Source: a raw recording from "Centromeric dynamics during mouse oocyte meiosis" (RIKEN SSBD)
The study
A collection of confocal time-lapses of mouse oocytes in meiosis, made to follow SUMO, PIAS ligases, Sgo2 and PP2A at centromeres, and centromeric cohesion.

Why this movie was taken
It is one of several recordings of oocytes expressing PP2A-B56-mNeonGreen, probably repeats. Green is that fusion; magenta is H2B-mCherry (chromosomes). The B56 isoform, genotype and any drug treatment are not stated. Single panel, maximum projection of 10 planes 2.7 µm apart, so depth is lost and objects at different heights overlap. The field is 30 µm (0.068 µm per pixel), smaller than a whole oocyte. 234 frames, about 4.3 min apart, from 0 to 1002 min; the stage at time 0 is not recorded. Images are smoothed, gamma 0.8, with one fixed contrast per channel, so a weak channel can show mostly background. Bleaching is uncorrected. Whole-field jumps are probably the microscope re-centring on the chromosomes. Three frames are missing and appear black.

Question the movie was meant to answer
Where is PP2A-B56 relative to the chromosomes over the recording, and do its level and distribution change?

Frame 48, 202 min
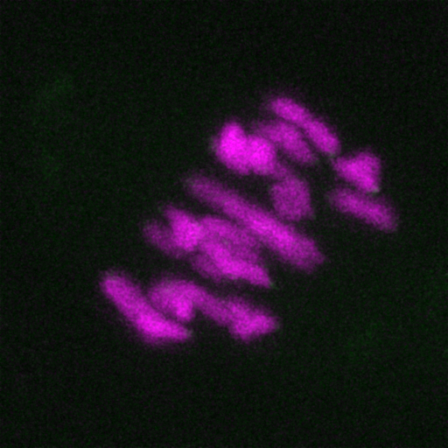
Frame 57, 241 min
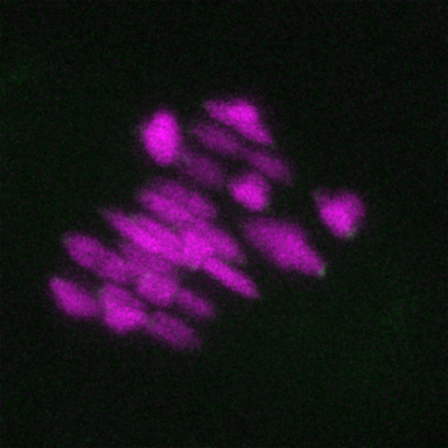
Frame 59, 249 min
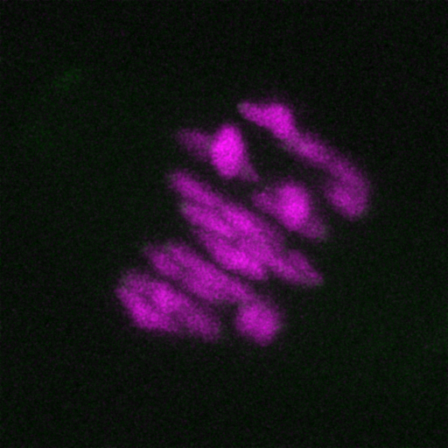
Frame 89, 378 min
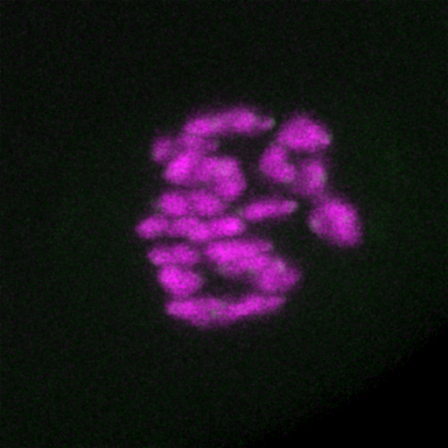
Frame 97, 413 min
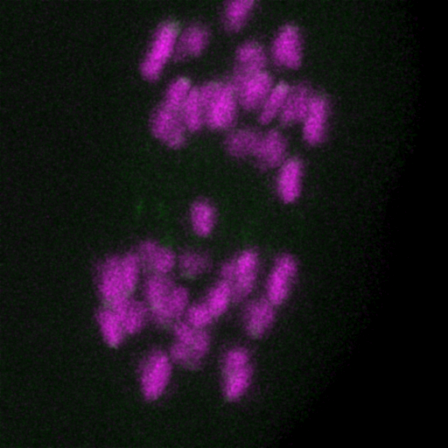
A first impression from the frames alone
PP2A-B56 builds up along chromosome arms late in meiosis I, shortly before arm cohesion must be cut. Frames: the excess of fusion on chromosomes rises about fourfold from 249 to 378 min, on arms as well as in foci, while H2B-mCherry and the cytoplasmic haze change little. Knowledge: Sgo2 moves off arms toward kinetochores by metaphase I, and PP2A-B56 protects cohesin by dephosphorylating Rec8, so arm loading this late does not match the simple model. Inference: the arm pool may use another receptor and may not act on Rec8, because anaphase I still proceeds. Alternatively, excess tagged protein binds sites it would not normally occupy.

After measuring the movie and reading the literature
Phosphatase coats whole chromosomes before anaphase I
In four of four filmed mouse egg cells, a tagged phosphatase best known for protecting chromosome centres also built up along the whole length of the chromosomes before the first division and partly fell as they separated; why it does so, and whether the untagged protein does, was not tested.

What cannot be tested comes first: these movies have no centromere marker, depletion, mutant or untagged control, and do not show Rec8. They can say where the tagged phosphatase is, not what holds it there or what it does.

PP2A-B56 at the centromere is thought to keep Rec8 dephosphorylated while arm cohesin is cut in meiosis I. In the main oocyte dots appear first; from about 220 min a diffuse signal fills the bivalents and rises until just before anaphase I. Total chromosome excess grows 3.6-fold by 378 min, against 1.2-fold for H2B and 1.3-fold for the haze.

Could the projection have made this? It merges heights and its planes are 2.7 µm apart, so dots could be blurred or missed. Two controls speak against that. Chromatin well away from dots carries about four to seven times the excess of non-chromatin at the same distance. Late in meiosis I, all core chromatin exceeds the 95th percentile of the surroundings in four of four oocytes, against 5-10% for a shifted mask. Bleed-through can supply at most an eighth to a fifth. The projection does prevent deciding between chromosome axis and whole chromatin.

The build-up occurs in four of four oocytes: arms rise 2.9-4.8-fold over about three hours. Foci rise too, 1.5-2.2-fold after noise correction, so the pools differ in rate rather than one replacing the other. Arm/H2B falls 34-51% at anaphase I in four of four; half to two thirds remains. It later exceeds its first peak in three of four; the main oocyte, whose imaged chromosomes then lie in a small deteriorating cell, is the exception.

I favour a chromosome-wide partner with M-phase-dependent binding, at about even odds. RepoMan fits the anaphase fall, but in human cells its B56 binding is already maximal in prometaphase, which does not fit the slow climb. KIF4A fits the midzone better than the arms. Excess tagged protein is nearly as likely: background cytoplasm rises modestly in three of four oocytes, though not in the main one, and endogenous B56 was not examined. Homologs separate near the peak in all four, so arm signal does not block arm cleavage. That is compatible with the usual model, which needs protection at centromeres but not absence of B56 elsewhere.

The nearest paper opened reports gradual Sgo2 and PP2A loading at oocyte centromeres. What may be new is the live arm time course, for tagged protein in four oocytes. The source paper was not found; the movie is labelled Fig. S2B, so it may already show this.

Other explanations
1. Excess tagged B56 slowly filling weak chromatin sites as the construct accumulates: about 35%, not excluded; may coexist with the best explanation. For: steady rise for hours; MII exceeds MI in 3 of 4; far-cytoplasm signal also rises in some (L3 3.5→5.4, L14 1.9→2.6, L4 3.9→4.6 between about -270 min and the end of MI). Clipped black level and field position make these small values weak. Against: far signal is flat in L7 (8.8→8.5) while arms rise x4.8, and arm signal falls 34-51% at anaphase I in 4 of 4.
2. Sgo2 left on or reloaded on arms: about 15% as main receptor; overlaps in kind with the best explanation and is untested.
3. KIF4A as arm receptor: about 7%. For: strong midzone signal in all four. Against: KIF4A is reported to bind either condensin I or PP2A-B56, not both.
4. Blur, projection or missed foci: <4% as full cause.
5. H2B bleed-through: <3% as full cause; could supply up to 1/8-1/5.
6. Compaction: <3%; H2B per pixel x0.92-1.2.

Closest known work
Nearest, PMC12436617 (opened, passages): Sgo2 and PP2A at mouse oocyte centromeres increase from early to late prometaphase I. Same: gradual loading in MI. Differs: centromere region; arms not described in the passage seen. Left as new: a live arm time course with partial anaphase loss in four oocytes, for the tagged protein only.
PMC4703885 (opened, passages): Cdk1 promotes RepoMan-B56 binding, lost in anaphase. Same: M-phase-regulated chromosome-associated partner. Differs: human mitosis; maximal in prometaphase.
PMC7072534 (opened, passages): review of PP2A-B56 in mouse oocytes; centromere and kinetochore pools, no arm pool in passages seen.
PMC7108865 (opened, passages): KIF4A binds B56 or condensin I exclusively.
PMC5612927 (opened, passages): Mps1/Bub1 localise Sgo2 in oocytes.
PMC5268449 (opened, passages): Kif4 at microtubules and kinetochores in mouse oocytes.
PMC8629431, PMC8013787 (opened, passages): centromeric Rec8 protection and deprotection; no arm B56 time course in passages seen.
PMC8967304, PMC3480639: abstracts only.

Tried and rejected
Focus spill-over, missed foci, bleed-through, compaction and clipping were tested and do not account for the arm signal. A first focus measure (all DoG-positive pixels) is biased by faint arm specks and was replaced by the top 20 maxima; these had a noise floor, whose subtraction narrows the arm-focus contrast, most in L7 (x4.8 against x2.2). Mask and ring values after anaphase are spoiled by the midzone/midbody, so it was masked; those values remain less certain than the pre-anaphase ones. My first statement that the anaphase fall is 25-50% is corrected to 34-51%. Single-bivalent arm-to-tip profiles were not made because bivalents overlap. No test of Rec8 is possible.

